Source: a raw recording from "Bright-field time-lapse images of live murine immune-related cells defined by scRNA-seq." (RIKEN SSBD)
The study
The depositors filmed single live mouse cells without labels, then isolated each with an automated cell picker and assigned its type by single-cell RNA sequencing. One set covers three cell lines (T cell, leukemia, hematopoietic progenitor), apparently imaged as a mixture (inferred from the file name); another covers primary blood CD4+ T, CD8+ T and B cells.

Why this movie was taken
It is one of many single-cell recordings in a collection pairing live appearance with sequencing-defined type, and was not chosen for any event. This cell was assigned to the hematopoietic progenitor line. Greyscale bright field, one focal plane, 20x objective, inverted Nikon Ti2-E; brightness is optical contrast and depends on focus, not a reporter. 30 frames, 1 min apart, 0 to 29 min. The field is a 32 x 32 µm crop, enlarged fourfold from 100 x 100 px (0.08 µm per pixel as shown), so fine detail is limited. Contrast is fixed; no frames were dropped or averaged. The crop appears re-centred on the cell in each frame, so travel cannot be measured. No treatment is recorded; medium, temperature and substrate are unknown.

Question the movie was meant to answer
No specific question is stated; in general, what do the outline, size and internal texture of a cell of this type look like over half an hour, and do they change?

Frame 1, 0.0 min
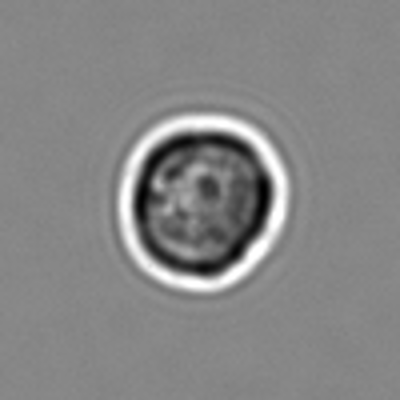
This is a single mouse hematopoietic progenitor-line cell, a non-adherent blood precursor that divides in suspension. Cells of this kind typically have a large nucleus with prominent nucleoli, a thin rim of cytoplasm packed with ribosomes, mitochondria and vesicles, and a contractile actin-myosin cortex under the membrane. Cortical tension pulls the cell toward a sphere, while local actin assembly or weakening of the cortex can push out ruffles or blebs. With no label or recorded treatment, the movie asks how much an undisturbed cell of sequencing-defined identity changes its outline and internal texture in half an hour.

The cell now appears intact and mostly rounded, about 11 µm across, with a sharp refractile edge that suggests a continuous membrane and a dense cytoplasm. One flank is flattened and slightly notched between two blunt corners, so cortical tension is probably uneven there, although contact with something out of focus cannot be excluded. A compact dark body nearly 2 µm wide, set in a smoother interior, is probably a nucleolus, but the nuclear boundary is not resolved. High-contrast granules crowd the cortex on the side roughly opposite the flattened flank, probably vesicles or mitochondria gathered beside the nucleus. The cell shows no extended protrusion, cleavage furrow or large bleb.

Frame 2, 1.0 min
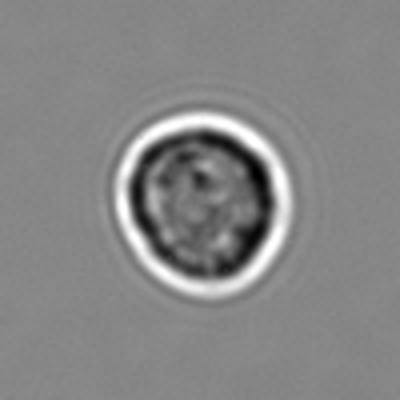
The progenitor's cortex has evened out on the flank that was notched: within a minute the indentation has filled and the membrane there bows outward in a smooth curve. Actin in the cortex of animal cells generally turns over in seconds to tens of seconds, so a local dent can be erased this fast as tension and internal pressure rebalance. The new outline is still not a perfect sphere, with gently flattened stretches on other sides, which fits a cortex that is being remodelled.

The interior has rearranged too. The granules crowded under the opposite cortex are no longer recognisable as a group, and dense material now lies just inside the former notch. So much change at once could mean that organelles moved, but the unattached cell may equally have rolled or shifted in focus, carrying the notch out of view. The presumed nucleolus is now smaller, darker and about 1 µm displaced, if it is the same body, so that identification is less secure.

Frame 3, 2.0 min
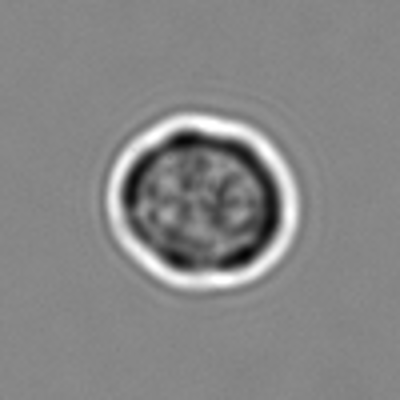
The progenitor's cortex is active again: a low, broad bump, roughly 2-3 µm wide and well under 1 µm high, now rises between two shallow dips on a side that was smoothly convex a minute ago, and the opposite side has flattened. Such a bump could be a small ruffle pushed out by actin assembly, or a patch of weakened cortex yielding to internal pressure. It is too low to call a bleb. The cell's long axis has also changed direction, and the cell is now mildly elongated, about 13.0 by 11.2 µm. Its projected area is about 4% larger than a minute ago and about 10% larger than at the start. That could mean the cell has flattened slightly or presents a broader side; projected area alone cannot show whether its volume changed.

The compact dark body I tentatively called a nucleolus can no longer be followed. Many small dark spots and curved strands now fill the interior, perhaps mitochondria and vesicles lying over the nucleus, or chromatin texture. Because texture changed everywhere at once, rolling or a focus shift probably contributes, so the new bump may partly be a different side coming into view.

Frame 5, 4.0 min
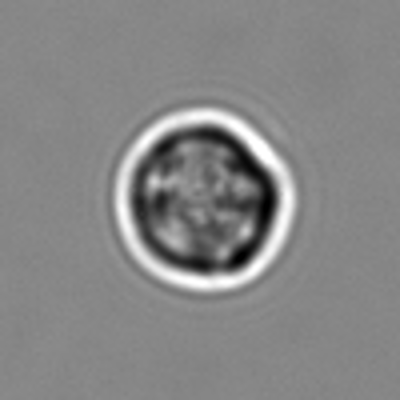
The progenitor's cortex keeps remodelling without settling into a sphere. The low bump lost its flanking dips within a minute and merged into a broad, rounded corner, so it was short-lived and never grew into a bleb or a lasting protrusion. The flank beside it flattened at the same time, and by 4 min it has sunk into a shallow dent about 3 µm long, while most of the remaining outline has become rounder. Uneven actomyosin tension could draw that flank in, with internal pressure rounding the cortex elsewhere. Projected area stays nearly constant, so there is no sign of swelling or shrinkage.

The granules are again arranged differently in each minute's view. They now leave a smoother zone near the centre, possibly the nucleus, with darker clumps toward the sides, but no boundary or nucleolus can be identified. Because this dent resembles the notch at the start, the cell may have rolled the same flank back into view; without a trackable landmark, rolling and fresh deformation cannot be separated.

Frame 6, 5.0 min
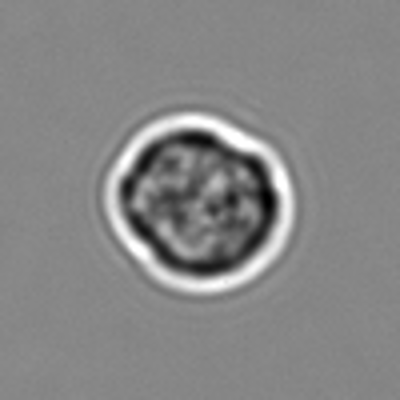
The progenitor's cortex now bends inward at more than one place, so the uneven tension I proposed is probably not confined to one weak or pulled-in flank. The dent seen at 4 min, if it is the same one, lies about 2 µm further around the edge, has a sharper inner corner and is about 0.3 µm deep. Beside it a low, blunt shoulder bulges between this dent and a fainter dip. A second shallow dent has appeared on the roughly opposite flank, which was smoothly convex a minute ago. In-plane turning could carry the first dent around but would not create the second, so the cortex deformed or the cell rolled out of plane. The cell is mildly elongated, about 12.8 by 11.2 µm, and the two dents lie near its short axis, as a young cleavage furrow would. They are shallow, unequal and seen at one time point, so patchy cortical tension remains the likelier reading, but a furrow cannot be dismissed on shape alone.

The smoother central zone is now crossed by dark clumps and two spots about 1 µm wide, which weakens its reading as the nucleus. Projected area remains similar.

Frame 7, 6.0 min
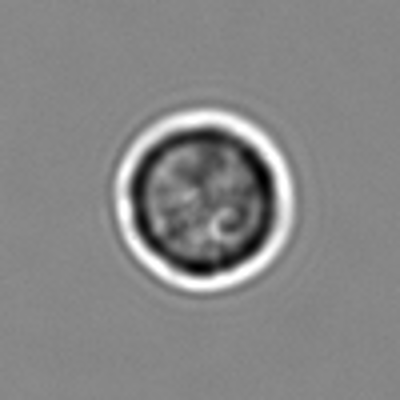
The progenitor has rounded up: both dents from a minute ago have gone and its outline is now nearly circular, the closest to a sphere so far. A more even cortical tension, with internal pressure pushing the indented patches back out, would do this within a minute. Losing both dents together argues strongly against the start of a cleavage furrow, which would be expected to deepen. The cell has shortened by about 0.8 µm along its former long axis and widened by about 0.5 µm across it, so its contents were mostly redistributed within the plane. Projected area fell by less than 2%, too little to show that the cell also thickened, and rolling or a focus shift could contribute.

The interior is smoother and lower in contrast, and the two dark spots can no longer be followed. Near the cortex, a dark curved body about 2 µm across is now partly ringed by a bright arc; it could be a vacuole, a nucleolus or a fold in the nuclear envelope. Rounding alone is weak evidence for mitosis, and no condensed chromosomes are recognisable.

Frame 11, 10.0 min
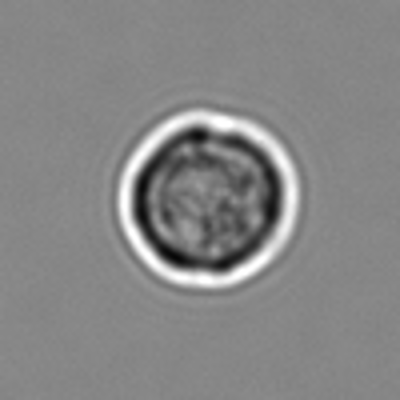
The progenitor held its rounded form for about another minute before its cortex began to dent again. From 6 to 7 min the outline changed very little and the arc-ringed body stayed in place, so the cell hardly rolled; only slight flattening and a faint dip appeared. By 8 min a shallow dent had formed on one flank, and it had largely gone by 9 min. By 10 min a sharper notch, about 2 µm wide, lies elsewhere, with a fainter dip roughly opposite. Local, short-lived changes in actomyosin tension would explain this, though after 7 min rolling could also bring different dents into view. The cell remains about as wide as before and unelongated, so the paired dips are not good evidence of a furrow.

An arc like that of 7 min lay across the cell at 8 min, and by 9 min none was recognisable. A fold or vacuole turning out of focus is possible. At 10 min a smoother, off-centre zone about 6 µm across, partly bounded by a dark curve, has granules crowded along one side; it is probably the nucleus beside an organelle-rich crescent. If so, an interphase nucleus and the brief rounding both argue against mitosis.

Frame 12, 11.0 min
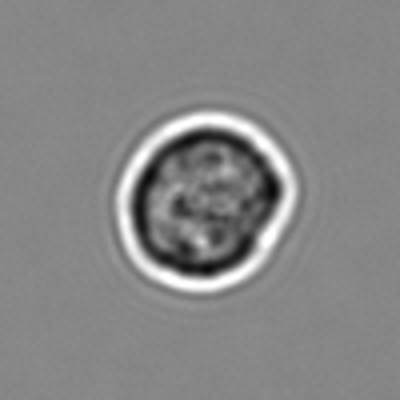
The progenitor's cortex has pushed or drawn its outline into a single blunt corner, making the cell more lopsided than at 10 min. Both earlier indentations have smoothed out, while one flank has straightened over about 4-5 µm and dips slightly in its middle. The corner, roughly 2-3 µm wide, lies between this flank and another flattened stretch. Actomyosin tension may be pulling both sides in, leaving the corner between them, or local actin assembly may be pushing the corner out; its blunt shape and brief history cannot separate these. In-plane turning could have carried the old notch around, but would not by itself remove the opposite dip. Projected area is about the same, so the cell shows no clear swelling or shrinkage.

The smooth off-centre zone and its granule-rich crescent have gone, replaced by scattered dark clumps about 1 µm across. Out-of-plane rolling could do this, but my nuclear identification, and the argument against mitosis built on it, are now weaker.

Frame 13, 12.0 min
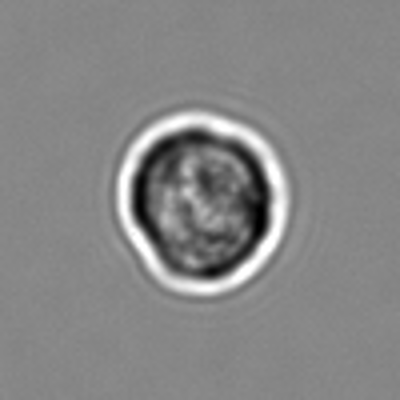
The progenitor's cortex has given up the blunt corner within a minute. The flank that formed it is now smoothly rounded, and the cell is about 1.2 µm shorter along the corner's axis and roughly 0.5 µm longer across it. Cortical actomyosin could have retracted the corner, sending its contents sideways, so it was no more lasting than the earlier bump. Elsewhere the outline bends in again, with a shallow notch about 2 µm wide at one edge and a straight to slightly concave stretch of roughly 4 µm on another flank. In-plane turning might have carried the old straight flank round to this place, but the notch sits where such a turn would put a smooth edge, so the cortex also deformed or the cell rolled out of plane. Projected area is about 3% smaller, too little to separate rounding in depth from a focus change.

The scattered clumps are replaced by a lighter, irregular strand between darker patches. This may be a gap between organelles or a nuclear fold, and no nuclear boundary is clear, so the question of mitosis stays open.

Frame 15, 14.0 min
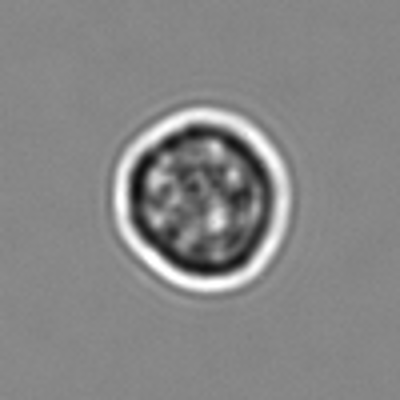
The progenitor's cortex relaxed one set of indentations and formed another, none lasting more than about a minute or two. By 13 min the small notch had opened into a nearly straight flank and the concave stretch had mostly filled out, while a new shallow dent, about 3 µm long, appeared on a previously convex side. By 14 min that dent had rounded out too, leaving a blunt polygon with several gently flattened sides. Shifting patches of actomyosin tension, opposed by internal pressure, would explain this. Part of the internal pattern kept its place from 12 to 13 min, so the dent that formed then is probably real deformation rather than another side rolling into view; from 13 to 14 min rolling is harder to exclude. There is no furrow or bleb, and no clear sign of swelling or shrinkage.

The interior was finely textured at 13 min, with a pale streak beside the cortex, but at 14 min several bright spots, about 1-1.5 µm wide, lie around a darker middle. They may be vesicles or lipid droplets acting as small lenses, or gaps between organelles. Their sudden appearance fits rolling or a focus change better than new organelles, and the nucleus remains unidentified.

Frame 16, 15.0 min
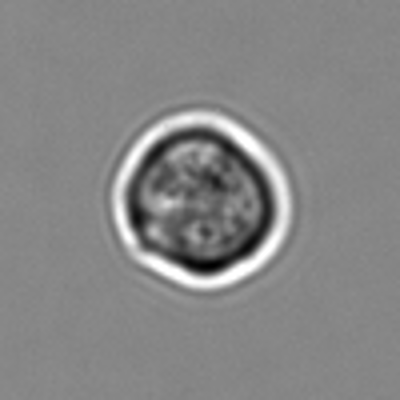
The progenitor's cortex has swung back from a blunt polygon to an indented outline, pushing or leaving out one broad, low bulge. The bulge, about 4-5 µm wide, sits between a shallow dent roughly 3 µm long, ending in a fairly sharp corner, and a fainter dip on its other side. The dent formed on a flank already flattened at 14 min, which fits tension increasing there while internal pressure holds the cortex out between the two dips. Actin assembly could also push it out, but it is too blunt and low to call a bleb or pseudopod. The darker, thicker rim beneath it may be organelle-poor cytoplasm or simply a sloping edge.

The bright spots have mostly faded, so they were probably a focus- or orientation-dependent view rather than stable droplets. A dark spot about 1 µm across, ringed by a paler halo, now lies near the bulge; it could be a vesicle or nucleolus. The nucleus remains unidentified.

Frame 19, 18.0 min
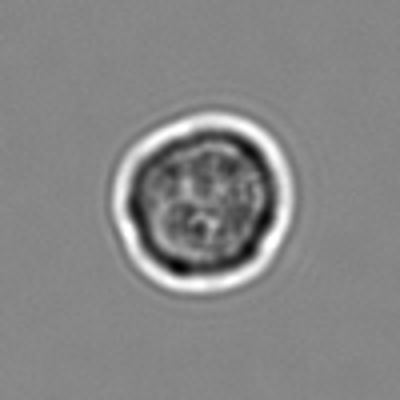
The progenitor's cortex first relaxed, then drew in at several places at once. By 16 min the broad bulge had merged into a rounder outline, leaving one gently flattened flank where the dent had been. At 17 min that flank was straighter and the roughly opposite one dipped beside a blunt corner. By 18 min three shallow indentations, about 2-4 µm wide, are spread around the edge. Their spacing does not fit a single cleavage furrow; scattered patches of actomyosin tension are likelier, and the similar projected area gives no sign of swelling or shrinkage.

From 15 to 17 min a pale spot stayed beside the flattened flank and a dark clump remained roughly across from it. If these are the same bodies, the cell did not roll far, which favours real cortical deformation then. Neither can be followed with confidence to 18 min, although the texture as a whole still partly matches, so any rolling in the last minute was probably limited. A pale contour inside the rim, already present in patches at 17 min, now follows more of the indented edge; it could be the nuclear envelope or an optical fringe, so the nucleus remains unidentified.

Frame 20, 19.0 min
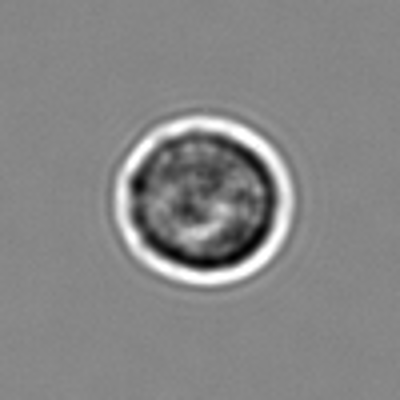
The progenitor's cortex has released most of its scattered indentations and drawn the cell into a smoother, slightly oval form, about 11.9 by 10.9 µm and less circular than at 6 min. Two of the three dents are now smoothly convex. The side between the remaining irregularities keeps a gently flattened stretch about 3 µm long, with a slight dip at one end and a small blunt corner at the other. More even actomyosin tension would do this, with internal pressure filling the dents. The cell is about 1.5 µm shorter along its former long axis and nearly unchanged along the other. Its projected area is about 7% smaller, the largest one-minute change so far. That could be the cell thickening in depth, though rolling, a focus shift or a real volume change cannot be excluded.

The pale contour inside the rim has largely gone, making a nuclear envelope there less likely. A bright curved band about 4 µm long now borders a dark central clump. It may be a nuclear edge or fold, or a gap between organelles; neither a nucleus nor condensed chromosomes can be identified.

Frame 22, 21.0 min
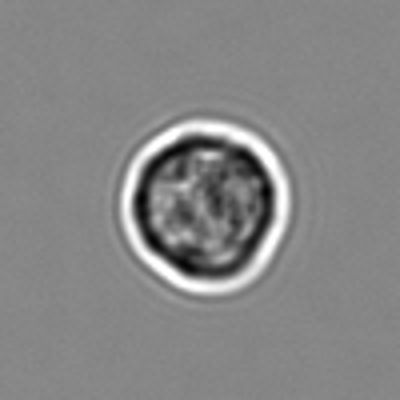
The progenitor's cortex abandoned its smooth oval shape within a minute, then moved its indentations to new places. At 20 min one flank drew in along a broad, shallow dent about 3-4 µm long, and two shorter dips formed to either side of it, one about a quarter of the way round. By 21 min the broad dent and that dip bulge outward again, and the third dip has nearly filled. Two newly flattened flanks, one slightly concave, now converge on a blunt, rounded end where the dip a quarter-turn away had been. Patches of actomyosin tension switching on and off, with internal pressure filling the relaxed sites, would explain this. From 20 to 21 min the cell became about 0.9 µm narrower across one axis and 0.7 µm longer across the other, with no furrow, bleb or sustained polarity.

A dark spot left in nearly the same off-centre position throughout may be one body, and the texture around it matches best from 19 to 20 min; if so, the cell rolled little then and the dents of 20 min are largely real. The bright curved band faded by 20 min and is replaced by short streaks and dark clumps, so it was probably not a stable nuclear edge.

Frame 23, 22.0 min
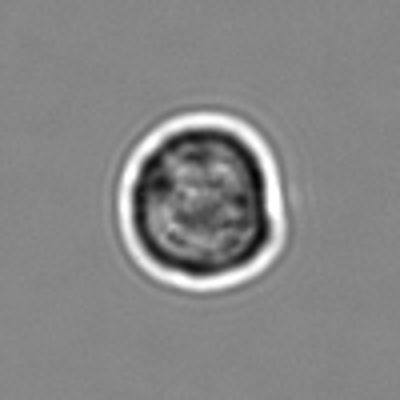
The progenitor's cortex has shifted its tension pattern again, drawing in one flank and leaving a single blunt corner beside it. This flank was convex at 21 min; it is now straight to slightly concave over about 5 µm and ends in a shallow notch against a corner roughly 2-3 µm wide. The two flattened flanks that converged on the blunt end have largely filled out, leaving only a small dip near that end. Local actomyosin contraction with pressure holding the corner out would do this, as at 11 min, though actin pushing is possible. In-plane turning might instead have carried the old concave flank and blunt end round, but the corner is narrower than that end. Projected area is similar, with no furrow or bleb.

Two dark spots about 1 µm wide now lie beneath opposite sides of the cortex, and the off-centre spot from 21 min cannot be followed with confidence. That weakens its use as evidence against rolling, and the nucleus remains unidentified.

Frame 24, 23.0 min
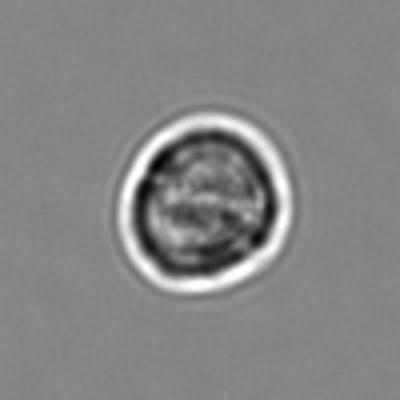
The progenitor's cortex has relaxed the flank it drew in a minute ago and flattened the neighbouring one. The notch and blunt corner are gone and that side is smoothly convex, while the next flank round is straight to slightly concave over about 4-5 µm. Actomyosin tension easing at one site and rising beside it would explain this, with internal pressure filling the relaxed patch. In-plane turning could instead have carried the same concave flank round, but the sharp corner did not travel with it unchanged, so some reshaping or out-of-plane rolling is also likely. Projected area is similar, with no furrow or bleb.

Inside, the two dark spots are no longer distinct. A pale band now crosses the cell's middle, separating a finely textured, dome-shaped zone, roughly 6-7 µm wide, from darker clumps and streaks. The dome may be nucleus beside organelle-rich cytoplasm, but similar zones have vanished before, so this remains a guess.

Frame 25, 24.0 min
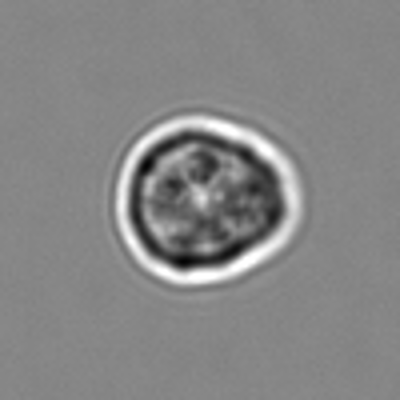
The progenitor's cortex has drawn in a second flank and left a broad, blunt end, about 5 µm wide, between it and the flank that was already concave at 23 min. The new flank was convex a minute ago and now has a shallow dip. The cell is about 1 µm longer toward the blunt end and nearly as much narrower across it, so this is probably redistribution of contents rather than swelling. Tension on both flanks could squeeze cytoplasm into the end, though actin assembly could also push it out. The older concave flank has stayed nearly in place, which argues against simple in-plane turning and favours real deformation.

The dome and pale band have gone, weakening their reading as nucleus and cytoplasm. Pale streaks now meet near the centre between dark clumps, the largest about 2-2.5 µm wide. The clumps may be nucleoli or organelles and the streaks gaps between them; nothing here identifies a spindle. Such complete change suggests that some out-of-plane rolling or focus shift contributes.

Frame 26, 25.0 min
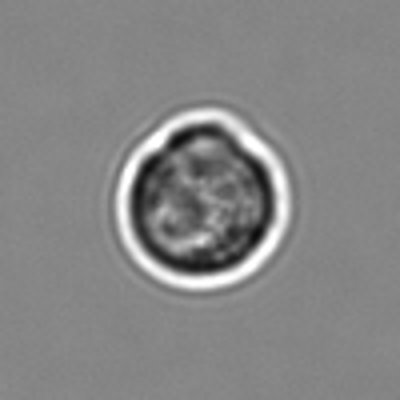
The progenitor's cortex now forms its most distinct bulge so far, a rounded cap about 5 µm wide at its base, between two inward bends, that rises roughly 0.7 µm above the curve of the rest of the cell, which has become nearly circular. Pressure may be pushing cytoplasm through a relaxed cortical patch whose edges are held in by tension, or actin assembly may be driving the cap outward. Its broad, low form and single time point make it bleb-like at most. The cell is about 1 µm longer toward the cap and about as much narrower across, at the same projected area, so redistribution again fits better than swelling. In-plane turning could have carried the blunt end from 24 min here, but the bends have sharpened, so some reshaping is also likely. They lie toward one end, which does not suggest a cleavage furrow.

Beneath the cap is a smooth, pale zone about 3 µm wide, possibly organelle-poor cytoplasm. The converging streaks have gone; a pale arc now partly encloses a darker area across the cell, perhaps nuclear, but unconfirmed.

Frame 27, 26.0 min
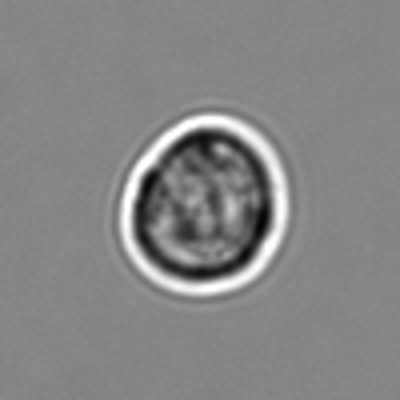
The progenitor's cortex has absorbed the cap within a minute, leaving a smooth, egg-shaped cell that still tapers toward the same end. One of the two inward bends has filled out completely. The other persists as a shallower notch, just over 1 µm further from the tip, with a nearly straight flank between. The cell is about as long as before and only slightly narrower, so the cap seems to have merged with the body as its base widened, rather than being pulled back in. Cortical tension easing at its edges would do this. The short life fits a bleb-like bulge but does not exclude actin-driven pushing or rolling. A short flattened stretch lies roughly opposite the notch, but it scarcely bends inward, so it gives no real evidence for a furrow.

The pale zone beneath the cap has given way to dark clumps and a bright spot, so it was not a lasting organelle-free region. A pale arc opposite the tip may persist, which would limit rolling, but the nucleus remains unidentified.

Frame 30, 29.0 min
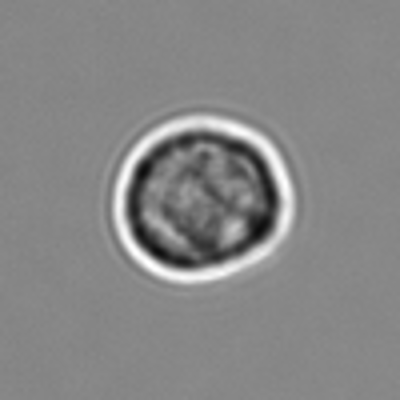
The progenitor's cortex ends the half hour as it began, still remodelling without dividing or settling into one shape. The tapered end at 26 min broadened within a minute, while a nearly straight flank and a blunt corner took its place elsewhere. At 28 min the cell was no rounder, but its long axis had swung and one side of its edge had become fainter and doubled, with a second, weaker outline just outside the first. By 29 min a flank on that side is straight to slightly concave over about 5 µm beside a new blunt corner, and its edge is still smeared outward by about half a micrometre. This may be a thin rim of membrane lying out of focus, which would be the nearest thing to a spread protrusion this cell has shown, or the cell may have tilted or moved during the exposure. Projected area inside the sharper edge is similar, which fits redistribution or turning better than swelling. The notch at 26 min never deepened, so it was not a furrow. Shifting actomyosin tension remains the likeliest driver, with rolling probably contributing.

The interior changed with each view. A finely textured zone about 5 µm wide now lies between a pale band and a dark oblique line. It may be the nucleus and a fold, but similar zones did not last. The cell keeps its size and a continuous edge, with no sign of death; its cell-cycle stage stays unresolved.

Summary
This hematopoietic progenitor-line cell behaves as a pressurised body inside an actomyosin cortex. Uneven cortical tension can indent one patch while internal pressure fills another; this mechanism is inferred, because neither actin nor myosin is labelled. The cell began mostly round, about 11 µm across, with one notched flank (0 min) that filled within a minute. Shallow dents, at most about 0.3 µm deep, flattened flanks and blunt corners then came and went, mostly within one or two minutes. The cell was mildly elongated at 2 and 5 min, nearly circular at 6 min, and held that form with little change to 7 min before denting again. A broad bulge appeared at 15 min, a smoother oval at 19 min, and a concave flank with a sharp corner at 22 min. The most distinct cap, only about 0.7 µm high, formed at 25 min and merged into a tapered end at 26 min. At 28-29 min one side of the edge became faint and doubled, perhaps a thin rim out of focus. Projected area stayed between about 100 and 112 µm² without a lasting trend, and no division or sign of death appeared. Internal texture matched in only a few successive minutes; rolling or focus shifts probably explain much of the rest.

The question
The movie partly answers it. Over half an hour this progenitor kept a continuous edge and a similar size while its outline changed repeatedly: notched at 0 min, nearly circular at 6 min, bulged at 15 min, concave with a corner at 22 min and flattened on one side at 29 min. It made no extended protrusion, large bleb or furrow that deepened. Its interior was granular and variable, but a nucleus was never securely identified, and real organelle movement cannot be separated from rolling or focus change. Cell-cycle stage therefore stays unresolved. This compact form does not define the line: of three other cells assigned to it in the same collection, two carried knobs or tapering tails and one was compact for much of its recording, while a T-line cell also showed shallow, shifting dents. With so few cells and unknown culture conditions, no feature here can be called characteristic.

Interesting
1. The cortex made indentations at changing sites without sustained polarity. This could mean patchy, short-lived actomyosin contraction. I am moderately confident that some deformation is real, because new dents formed between 12 and 13 min and between 19 and 20 min while the internal texture partly kept its place, but the cause is a guess. Imaging labelled actin and myosin in three dimensions every few seconds, with and without a myosin inhibitor, would test it.

2. The cap at 25 min had merged into the cell body by 26 min, apparently by widening at its base. It could be a small bleb, an actin-driven bulge or another side rolling into view; confidence is low. Fast membrane and actin imaging would show whether the membrane first bulges without actin beneath it.

3. Projected area rose by about 10% from 0 to 2 min and fell by about 7% from 18 to 19 min, but hardly changed when the cell became nearly circular at 6 min. The larger changes may be the cell flattening and thickening, or a change of view or focus; confidence is low. Three-dimensional volume measurement with a DNA dye would test this and check for mitosis.

